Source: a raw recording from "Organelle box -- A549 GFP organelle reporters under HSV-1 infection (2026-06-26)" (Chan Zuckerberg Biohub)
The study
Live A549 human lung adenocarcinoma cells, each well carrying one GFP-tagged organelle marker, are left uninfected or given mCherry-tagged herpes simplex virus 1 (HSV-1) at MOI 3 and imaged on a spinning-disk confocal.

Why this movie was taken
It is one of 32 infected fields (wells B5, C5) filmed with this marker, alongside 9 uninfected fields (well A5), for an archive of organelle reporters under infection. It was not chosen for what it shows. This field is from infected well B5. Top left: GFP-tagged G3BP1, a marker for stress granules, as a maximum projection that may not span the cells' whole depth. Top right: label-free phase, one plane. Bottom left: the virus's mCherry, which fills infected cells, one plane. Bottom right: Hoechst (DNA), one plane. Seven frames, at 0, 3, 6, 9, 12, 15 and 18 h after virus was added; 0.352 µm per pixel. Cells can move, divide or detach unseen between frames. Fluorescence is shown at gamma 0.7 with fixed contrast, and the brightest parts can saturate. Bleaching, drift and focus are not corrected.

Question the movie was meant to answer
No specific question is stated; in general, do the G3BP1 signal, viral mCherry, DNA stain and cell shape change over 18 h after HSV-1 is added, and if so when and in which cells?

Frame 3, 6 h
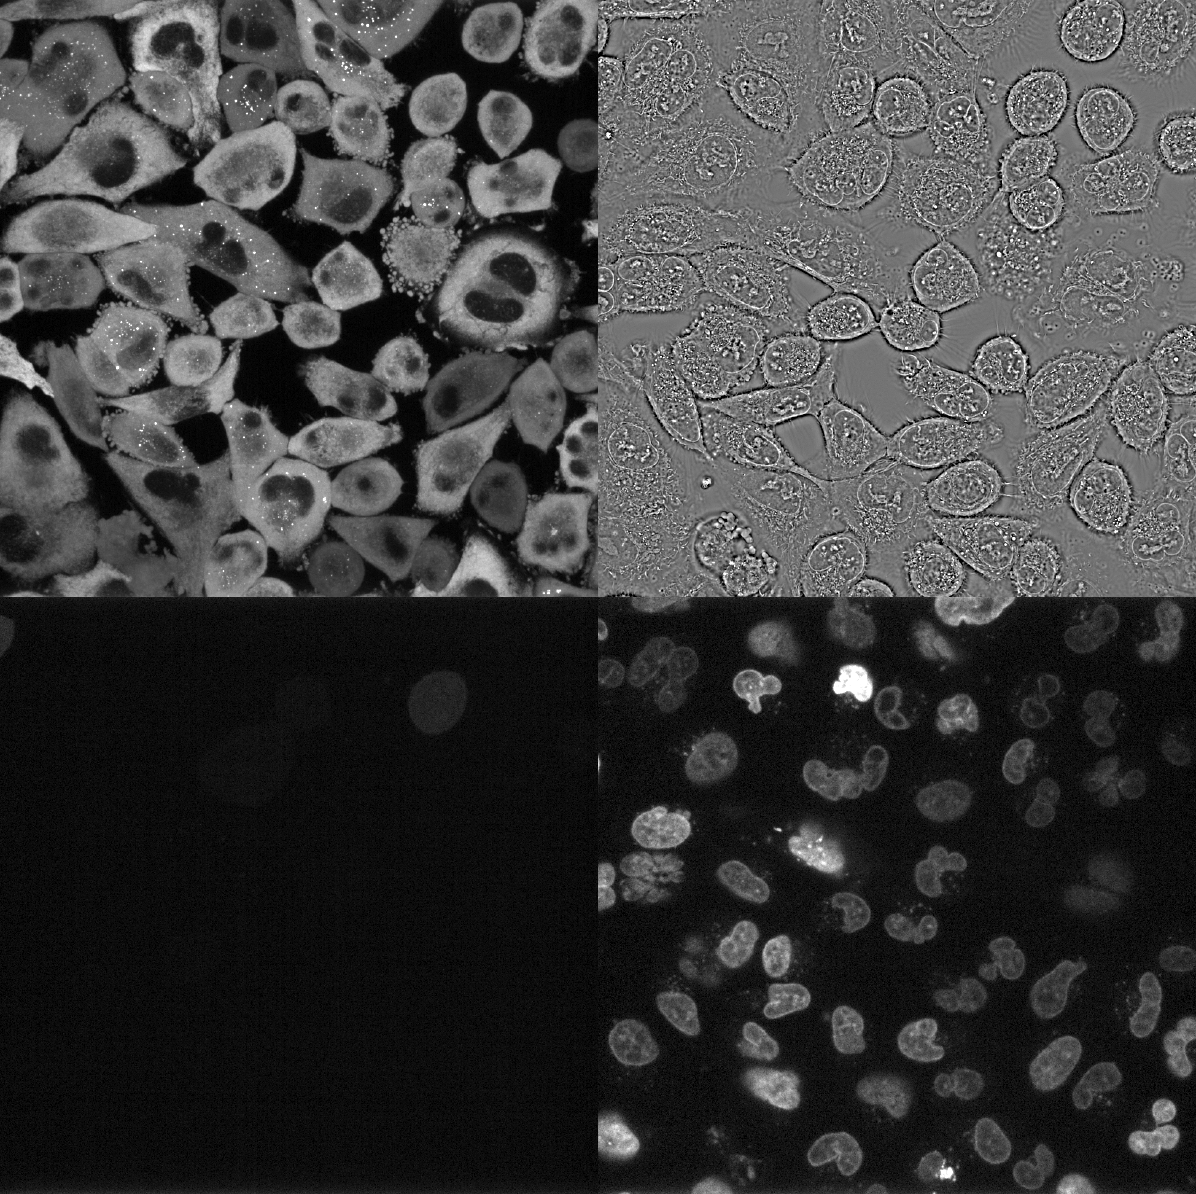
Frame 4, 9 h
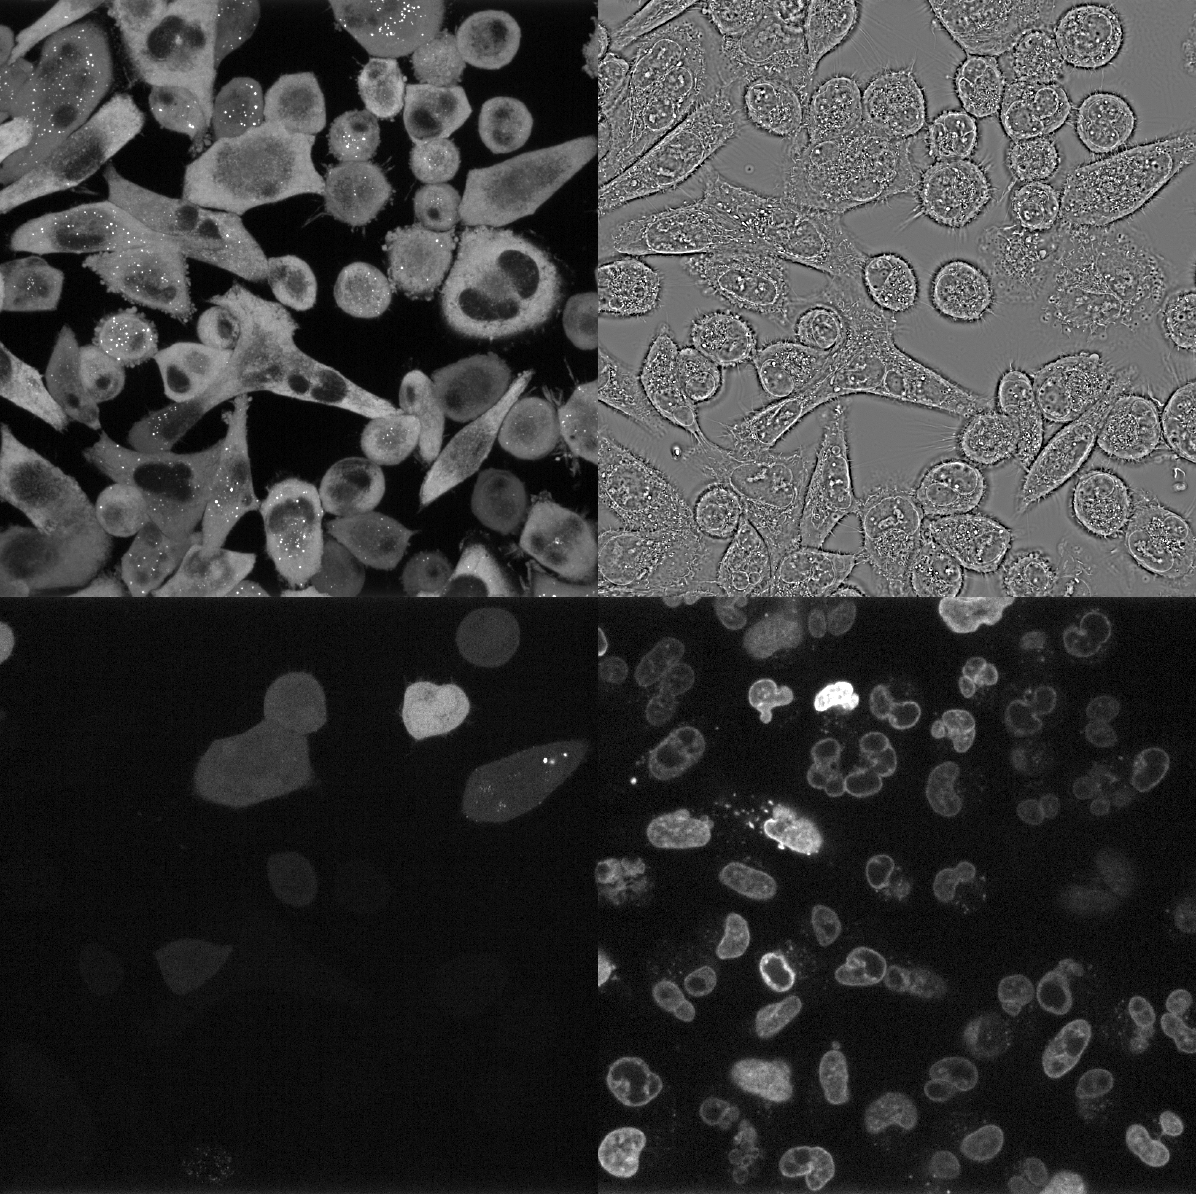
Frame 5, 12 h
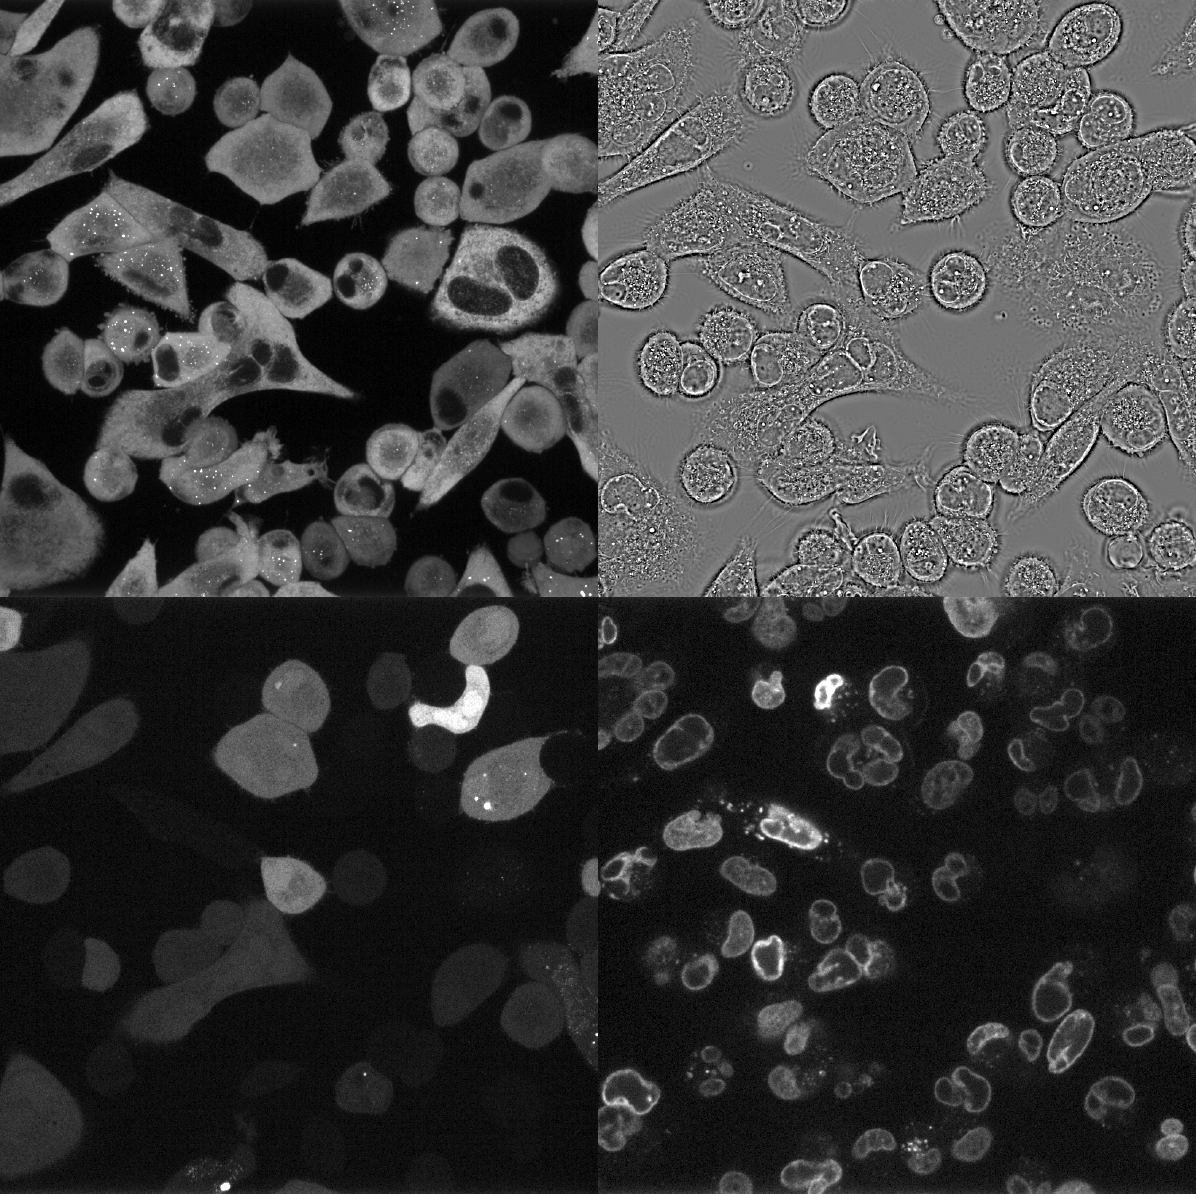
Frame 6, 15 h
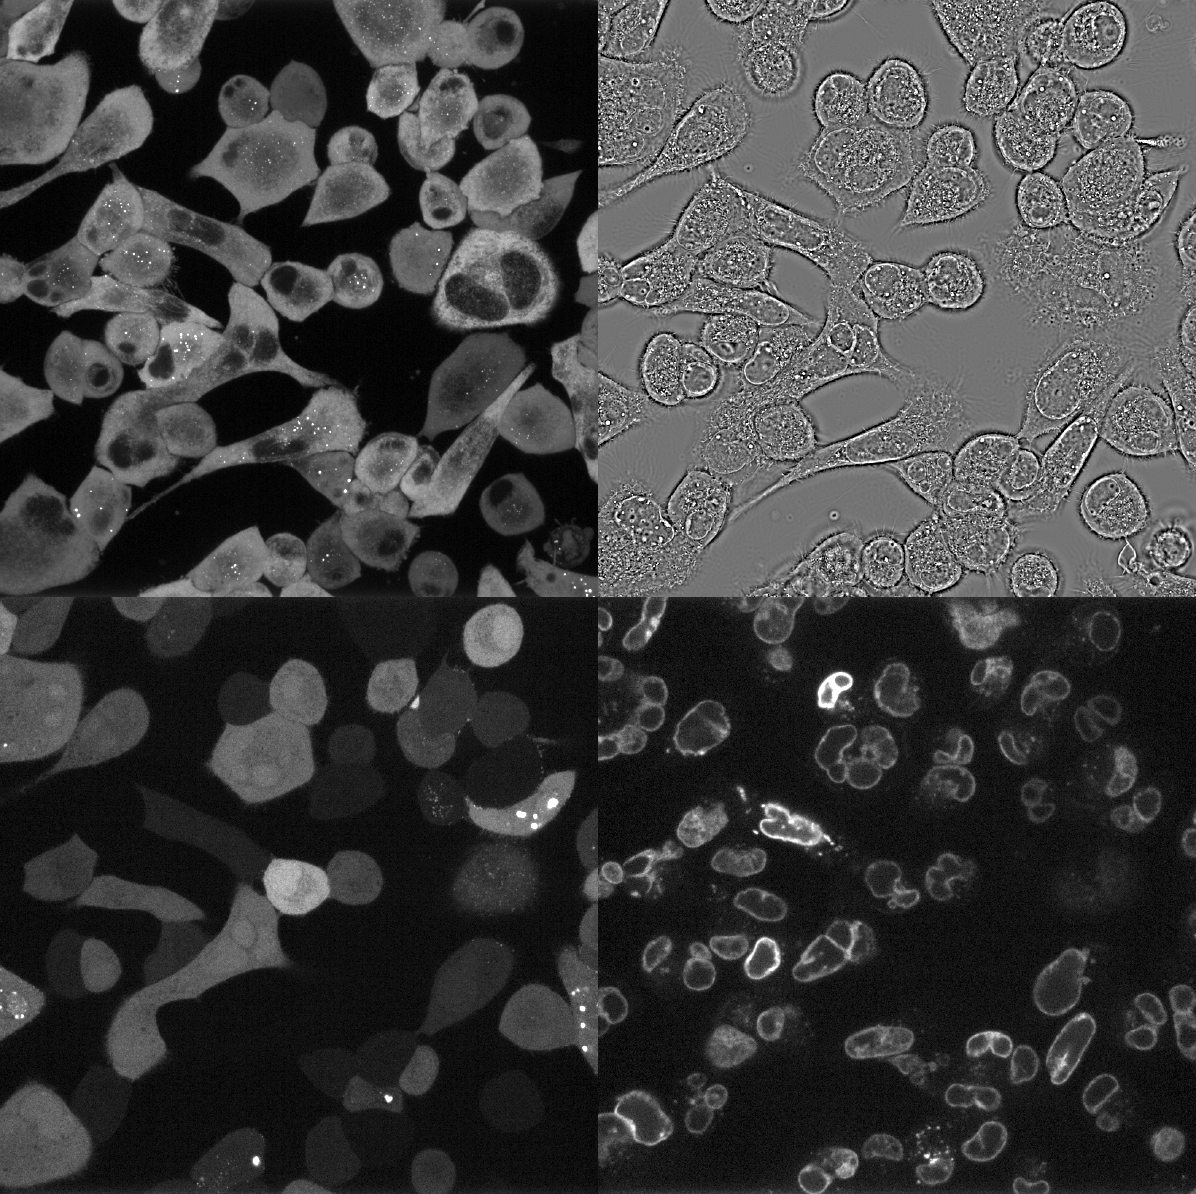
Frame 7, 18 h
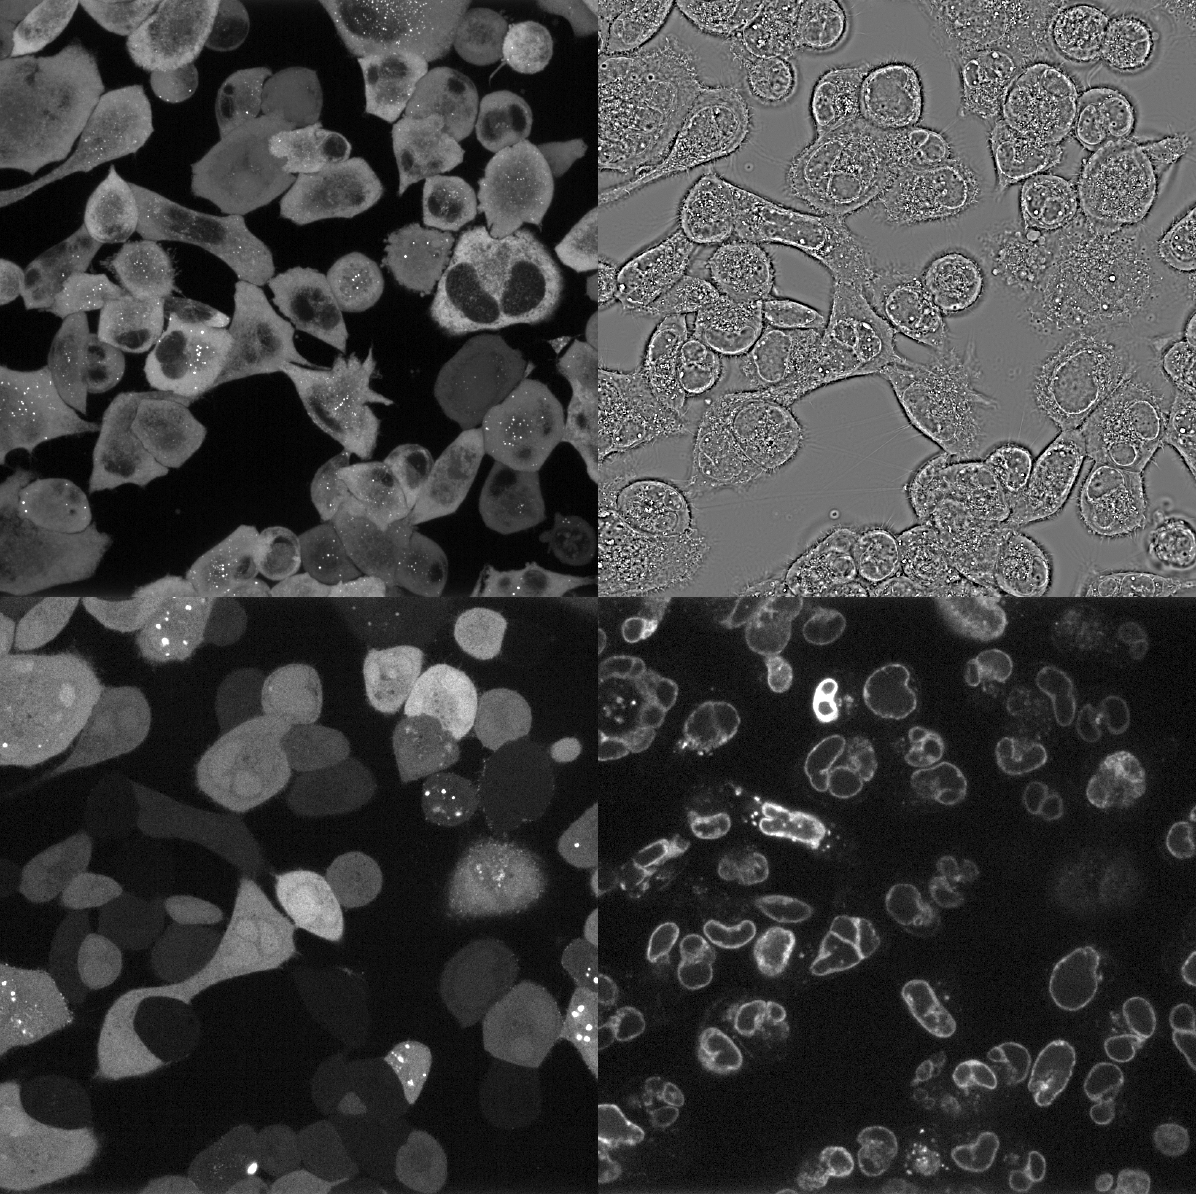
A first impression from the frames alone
G3BP1 condensates appear or persist late, after viral mCherry is already being made. Frames show: the rounded cell toward the right side has only faint puncta at 15 h and many at 18 h, with little change in mCherry. The spread left-edge cell also looks smoother at 15 h and clearly punctate at 18 h. The cell beside the multinucleate one gains puncta by 12 h and keeps them. Known: HSV-1 Us11, ICP34.5 and vhs limit dsRNA sensing and stress granules, so early expression without later condensation is the expected order. Inference: control may fail or lapse in individual cells late in infection, or a different condensate such as RNase L bodies may be forming. More than one cell doing this makes a single-cell accident less likely.

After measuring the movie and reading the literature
Late G3BP1 dots in a few infected cells
In a few herpes-infected lung cells that were already making viral protein (7 of 108 cell-like regions, 4 of them with a steadily rising viral signal), small dots of the stress-granule protein G3BP1 appeared between 12 and 18 hours; most such regions stayed smooth.

The tests that would decide the first reader's interpretation cannot be run here: through-focus stacks, faster imaging, eIF2-alpha phosphorylation, poly(A) and dsRNA staining, PKR and RNase L knockouts. What can be judged is whether G3BP1 dots appear after viral mCherry.

They do in a few cells. Two of the three named cells hold. The round cell at right stays in place from 9 h; its mCherry rises from 4.5 to 38.6 by 15 h with GFP nearly smooth, and bright dots go from 1 to 14 by 18 h. The weak cell beside the multinucleate one gains faint dots at 12 h, bright ones from 15 h. The left-edge cell showed only its tip at 15 h and cannot be used.

Across four infected fields in two wells, 7 of 108 cell-like regions that were mCherry-positive from 12 to 18 h went from smooth to dotted, none reversed and 86 stayed smooth; 0 of 108 uninfected regions did so. Three of the seven have jumping or falling mCherry and may mix cells, leaving 4 of 108, and C5_15 has none of 32. One of the four was also inspected by eye: a lobed, strongly positive cell in C5_4.

Several results go against a broad effect. Dots are densest where mCherry is low and scarcest where it is high (18.0 against 2.0 per 10,000 pixels at 15 h), and many mCherry-negative cells are dotted by 6-9 h. At absolute contrast 25 the pooled count does not rise (251, 235, 251), though it does at 40 (57, 82, 117) and at every relative threshold. In the most strongly positive area, most late dots come from C5_4 alone.

The GFP picture is a maximum projection of uncertain depth and mCherry is one plane, so overlapping cells or dots outside the stack could produce some switches. Projection is less likely for the right cell, where peak contrast tripled as diffuse GFP fell about 15%. GFP dots lack mCherry counterparts there, against bleed-through.

Incomplete or lapsing viral control is therefore an inference. Small RNase L-dependent bodies, known in A549, delayed infection and general distress remain open.

The nearest paper opened is a review, PMC4810271: granules do not accumulate with HSV-1 F or KOS, but form late with vhs-defective virus. What remains new is only the live order of events in a few cells, and this reporter virus's vhs status is not stated. The record reports no result.

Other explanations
1. RNase L-dependent bodies instead of stress granules: small round G3BP1 foci known in A549 [31]. Size fits; no RNA, PABPC1 or knockout data. Untested, about 35%.
2. Delayed or weak infection: cells still at an earlier, dotted stage. For: dots fall as mCherry rises [21]; the cell beside the multinucleate cell is weak. Against: the right cell was nearly smooth while mCherry rose from 4.5 to 38.6. About 30%.
3. General distress or cytopathic change, not lost viral control. For: rounding and cell loss in infected fields. Against: switching cells look intact in phase [9,22]; uninfected fields, same imaging, 0 of 108. Untested in infected wells, about 25%.
4. Geometry or detection: projection not spanning full depth, flattening, lower diffuse GFP raising relative contrast. For: GFP falls with time, and absolute contrast 25 shows no rise. Against: absolute contrast 40 does rise (57>82>117), control 127>127>104 [38]. About 20%.
5. Cell identity or overlap: correct for the left-edge cell; likely for up to 3 of the 7 regions [38].
6. mCherry bleed-through: not supported in the named cells [18]; not tested cell by cell elsewhere.

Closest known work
Nearest: PMC4810271 (opened, [28,34]), review. Stress granules are not seen to accumulate after HSV-1 F/KOS or HSV-2, but spontaneous ones form late in infection with vhs-defective HSV-1. Same: G3BP/TIA-1 granules late in HSV infection. Left as new: only the live single-cell order (reporter first, dots later) in a few cells, with a virus whose vhs status is not given.
PMC11083458 (opened at passages, [26]): HSV-1 vhs alone gives no G3BP1 granules, VZV and MDV homologues do; ectopic expression.
PMC6821131 (opened at passages, [29]): vhs limits dsRNA; vhs-null virus gives PKR activation and granules.
PMC9327678 (opened at passages, [37]): vhs-GFP virus, PKR phosphorylation raised, no PABPC1 foci.
PMC7008361 (opened at passages, [31]): small G3BP1 RNase L-dependent bodies in A549 after poly(I:C); no HSV in the passages read.
PMC13426940 (opened at passages, [36]): adenovirus mutants, not wild type, give G3BP1 granules in A549.
PMC11998503 (abstract only, [23,33]): pseudorabies IE180 inhibits granules.

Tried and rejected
Loose spot threshold (0.35), whole field: did not separate infected from uninfected [17]. Absolute contrast 25: no late rise [38], reported as evidence against. mCherry bleed-through: not supported [18]. Left-edge cell rejected as a switch [9,18]. B5_5 top-left dotted cells rejected: dots lie in low-mCherry cells beside or inside a bright neighbour [22]. Automatic regions were not checked one by one by eye; true whole-cell tracking is not possible reliably at 3 h gaps with overlapping cells. Not runnable: through-focus stacks, faster imaging, granule-type stains, knockouts.

